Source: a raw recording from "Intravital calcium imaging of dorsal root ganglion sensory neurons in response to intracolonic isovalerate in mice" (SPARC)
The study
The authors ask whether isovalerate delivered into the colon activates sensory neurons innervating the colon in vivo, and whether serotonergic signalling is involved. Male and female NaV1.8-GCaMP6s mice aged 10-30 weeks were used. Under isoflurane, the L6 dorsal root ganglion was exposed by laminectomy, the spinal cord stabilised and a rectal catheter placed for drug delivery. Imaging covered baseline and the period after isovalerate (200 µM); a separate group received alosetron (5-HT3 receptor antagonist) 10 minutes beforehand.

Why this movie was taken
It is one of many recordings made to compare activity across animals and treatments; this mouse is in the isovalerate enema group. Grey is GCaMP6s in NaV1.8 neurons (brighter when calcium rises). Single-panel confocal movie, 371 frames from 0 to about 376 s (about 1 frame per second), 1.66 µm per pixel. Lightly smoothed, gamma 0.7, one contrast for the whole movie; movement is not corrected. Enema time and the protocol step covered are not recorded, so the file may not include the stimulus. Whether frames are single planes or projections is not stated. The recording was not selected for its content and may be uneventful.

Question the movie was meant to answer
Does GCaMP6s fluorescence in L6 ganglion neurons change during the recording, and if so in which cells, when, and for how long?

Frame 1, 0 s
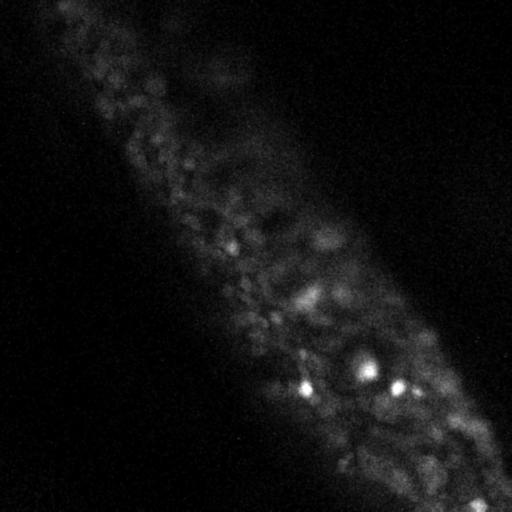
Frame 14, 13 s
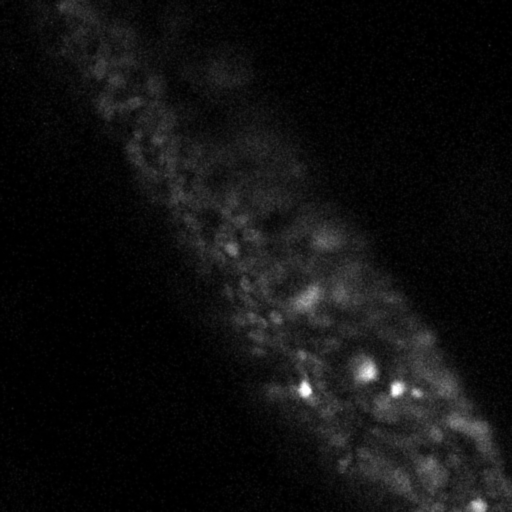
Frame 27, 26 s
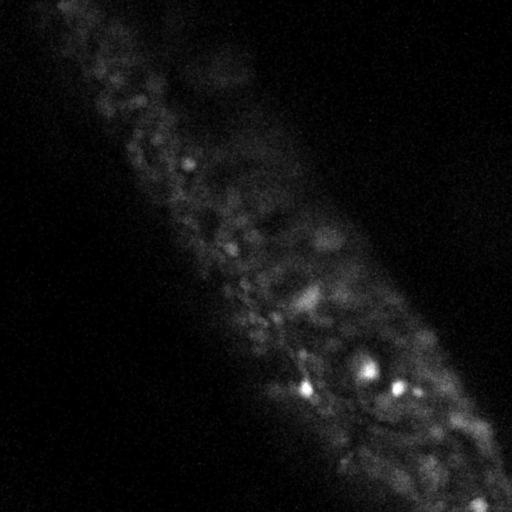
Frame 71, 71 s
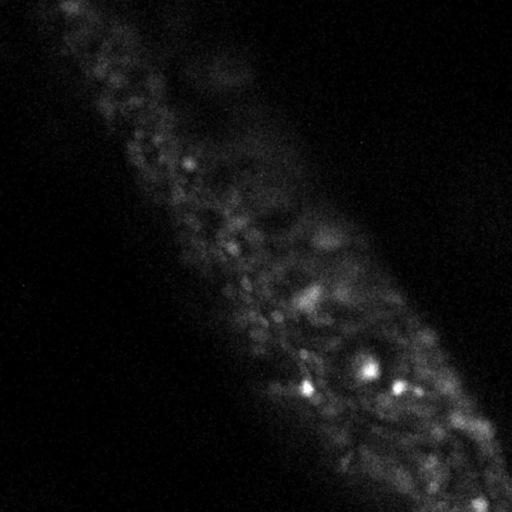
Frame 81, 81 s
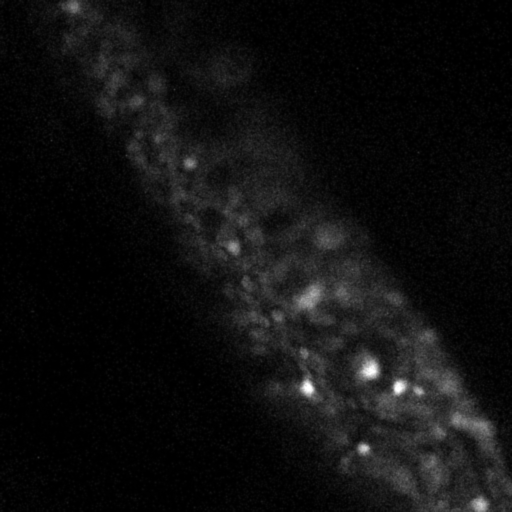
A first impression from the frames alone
One intense neuron fades smoothly over minutes while the cell touching it does not. Seen: this soma is among the brightest objects at 0 s, is clearly dimmer by 165 s, falls below its formerly weaker neighbour by about 250 to 300 s, and is nearly level with surrounding tissue at 376 s. The fall has no visible steps. The adjacent cell stays at least as bright, and the other two intense cells hold. Known: a GCaMP6s decay after a burst takes seconds, so a fall over minutes is not sensor kinetics. Inference: either calcium is slowly recovering from a load (surgical injury, or the end of tonic firing), or cytosolic reporter is leaking from a cell whose membrane has failed. The notes did not consider leakage, and the two readings mean opposite fates for the cell: recovery or death.

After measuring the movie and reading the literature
One bright sensory neuron dims over six minutes
One of eight bright objects in a living mouse ganglion lost about three quarters of its calcium-sensor glow over six minutes while its bright neighbours kept theirs; a slowly falling calcium level is the likeliest reason, but the cause, and whether the cell was recovering or dying, could not be tested.

First, what could not be tested: there is no z-stack, no calcium-insensitive colour, no death marker and no final stimulus. So the fade is seen, but its cause and the fate of the cell are not.

What is seen: one small soma loses about three quarters of its background-subtracted fluorescence over 376 s. It is 1 of 20 objects, and 1 of 8 bright ones, to fade this way here; the field median is 0.99. The other intense cells are clipped white, so I compared pixels that never clip: the fader goes from 131 to 45, the left intense cell from 122 to 115 and the largest from 114 to 108. General bleaching or laser drift is therefore a poor explanation.

Three details of the first reading change. The apparent early plateau is mostly clipping: unclipped rim pixels fall from 0 s at a nearly constant rate until about 260 s, then flatten; a shallow sigmoid beats an exponential. The soma ends about three times above local background. The neighbour is 33 µm away, with another active object between them.

GCaMP6s transients in DRG neurons recover in roughly 12 s (PMC6709205), so the sensor is not the limit. I infer a slow fall in calcium, at about 62%: a surgical load being cleared, or tonic firing slowing; these cannot be told apart. Focus loss is the main rival, about 20%. Width is constant while amplitude halves, against defocus, but grows by about 15% after frame 250, for it. Leakage from a dying cell is about 10%: no halo is measured, but dilution makes that weak. A small rise near frame 312 once looked like a sign of life; after correction for motion it is 2.1 against an SD of 2.0, so I withdraw it.

Could processing have produced the fade? Gamma, clipping and uncorrected movement do not, since it survives their correction. Clipping did create the plateau. Whether frames are single planes or projections is not stated; a single plane would leave more room for focus loss. The excerpt hides when the bright state began.

Fading objects also occur in 4 of 5 other movies, 7 of 152 objects, with a sixth case excluded as probable focus drift. Most turn diffuse or are not clearly somata, and only one keeps a compact outline by eye, so they show that fading is common, not that it has this cause.

The record does not mention such cells, and the probable parent paper could not be read. Bright unstimulated DRG somata are already known and excluded as likely damaged (PMC6709205). What is left as new is only the minute-scale fade of one in vivo: a modest caution when choosing baselines.

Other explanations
Local focus change (about 20%): one thin cell may leave the plane. For: late broadening (4.4 -> 5.0 px), 13% dip of the neighbour, internal shift of the largest cell by about 1 px, diffuse appearance of most similar objects in other movies. Against: no broadening during the first halving of amplitude, steady texture, other bright cells hold. Needs a z-stack.
Reporter leakage after membrane failure (about 10%): rings at 13-22 px are flat (29.7 -> 28.0, 30.4 -> 30.3), and the 10-13 px ring falls with the cell's blur. Weak evidence, because leaked protein dilutes. With the late rise withdrawn, nothing shows the cell still responding. PMC11232372 links trauma-loaded GCaMP-filled neurons with death.
Bleaching (about 5%): equally bright cells lose 5-6%; it would need one uniquely bleachable cell.
Display, clipping or drift artefact (about 3%): the fall survives in unclipped, gamma-corrected, registered pixels.

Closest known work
Nearest: PMC6709205 (opened): ex vivo mouse DRG, GCaMP6s. Cells strongly fluorescent without stimulation (average 4, range 0-12; n = 21 animals) were judged likely damaged in dissection and excluded. Same: a few intensely bright unstimulated somata after surgery. Differs: parvalbumin neurons ex vivo; no time course of such cells in the passages read. Transients decay with 2.6 s plus about 9 s residual. Left as new: only the minute-scale fading of one such cell in vivo.
PMC11017743 (opened): in vivo DRG GCaMP6s; nerve lidocaine silences firing and reveals the true calcium baseline; cites saturation near 0.5 Hz. Differs: imposed block.
PMC11232372 (opened): trauma-loaded, unresponsive GCaMP-filled neurons related to death in neonatal brain slices. Differs: cortex; no fading cell in the passages read.
PMC6625980 (opened): spontaneous DRG transients of 5.8 s; prolonged elevation after formalin. Differs: stimulus-evoked.
PMC5106201 and PMC13588332, opened: in vivo DRG imaging; nothing matching in the passages read.

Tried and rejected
Late rise at frames 306-318 as a sign of life: third largest of 40 objects (+11.9, SD 4.8), but the fader's own sliding 12-frame values span +10.6 to -8.3 (SD 4.9), its fast fluctuations correlate about 0.45 in size with both shift axes and both bright cells, and the corrected rise is 2.1 against SD 2.0: withdrawn.
Rise at 340-348: adjacent object at 388,409 lights up. Rise at 197-206: coincides with a 1 px shift.
'No broadening' over the whole movie: withdrawn; true only to about frame 250.
Single exponential: rejected against a sigmoid. Early plateau: mostly clipping. Steps: none beyond one coincident with movement. Leak halo: none measured. other9 (188,278) as a repeat: dropped after field normalisation. other6: probable focus drift.

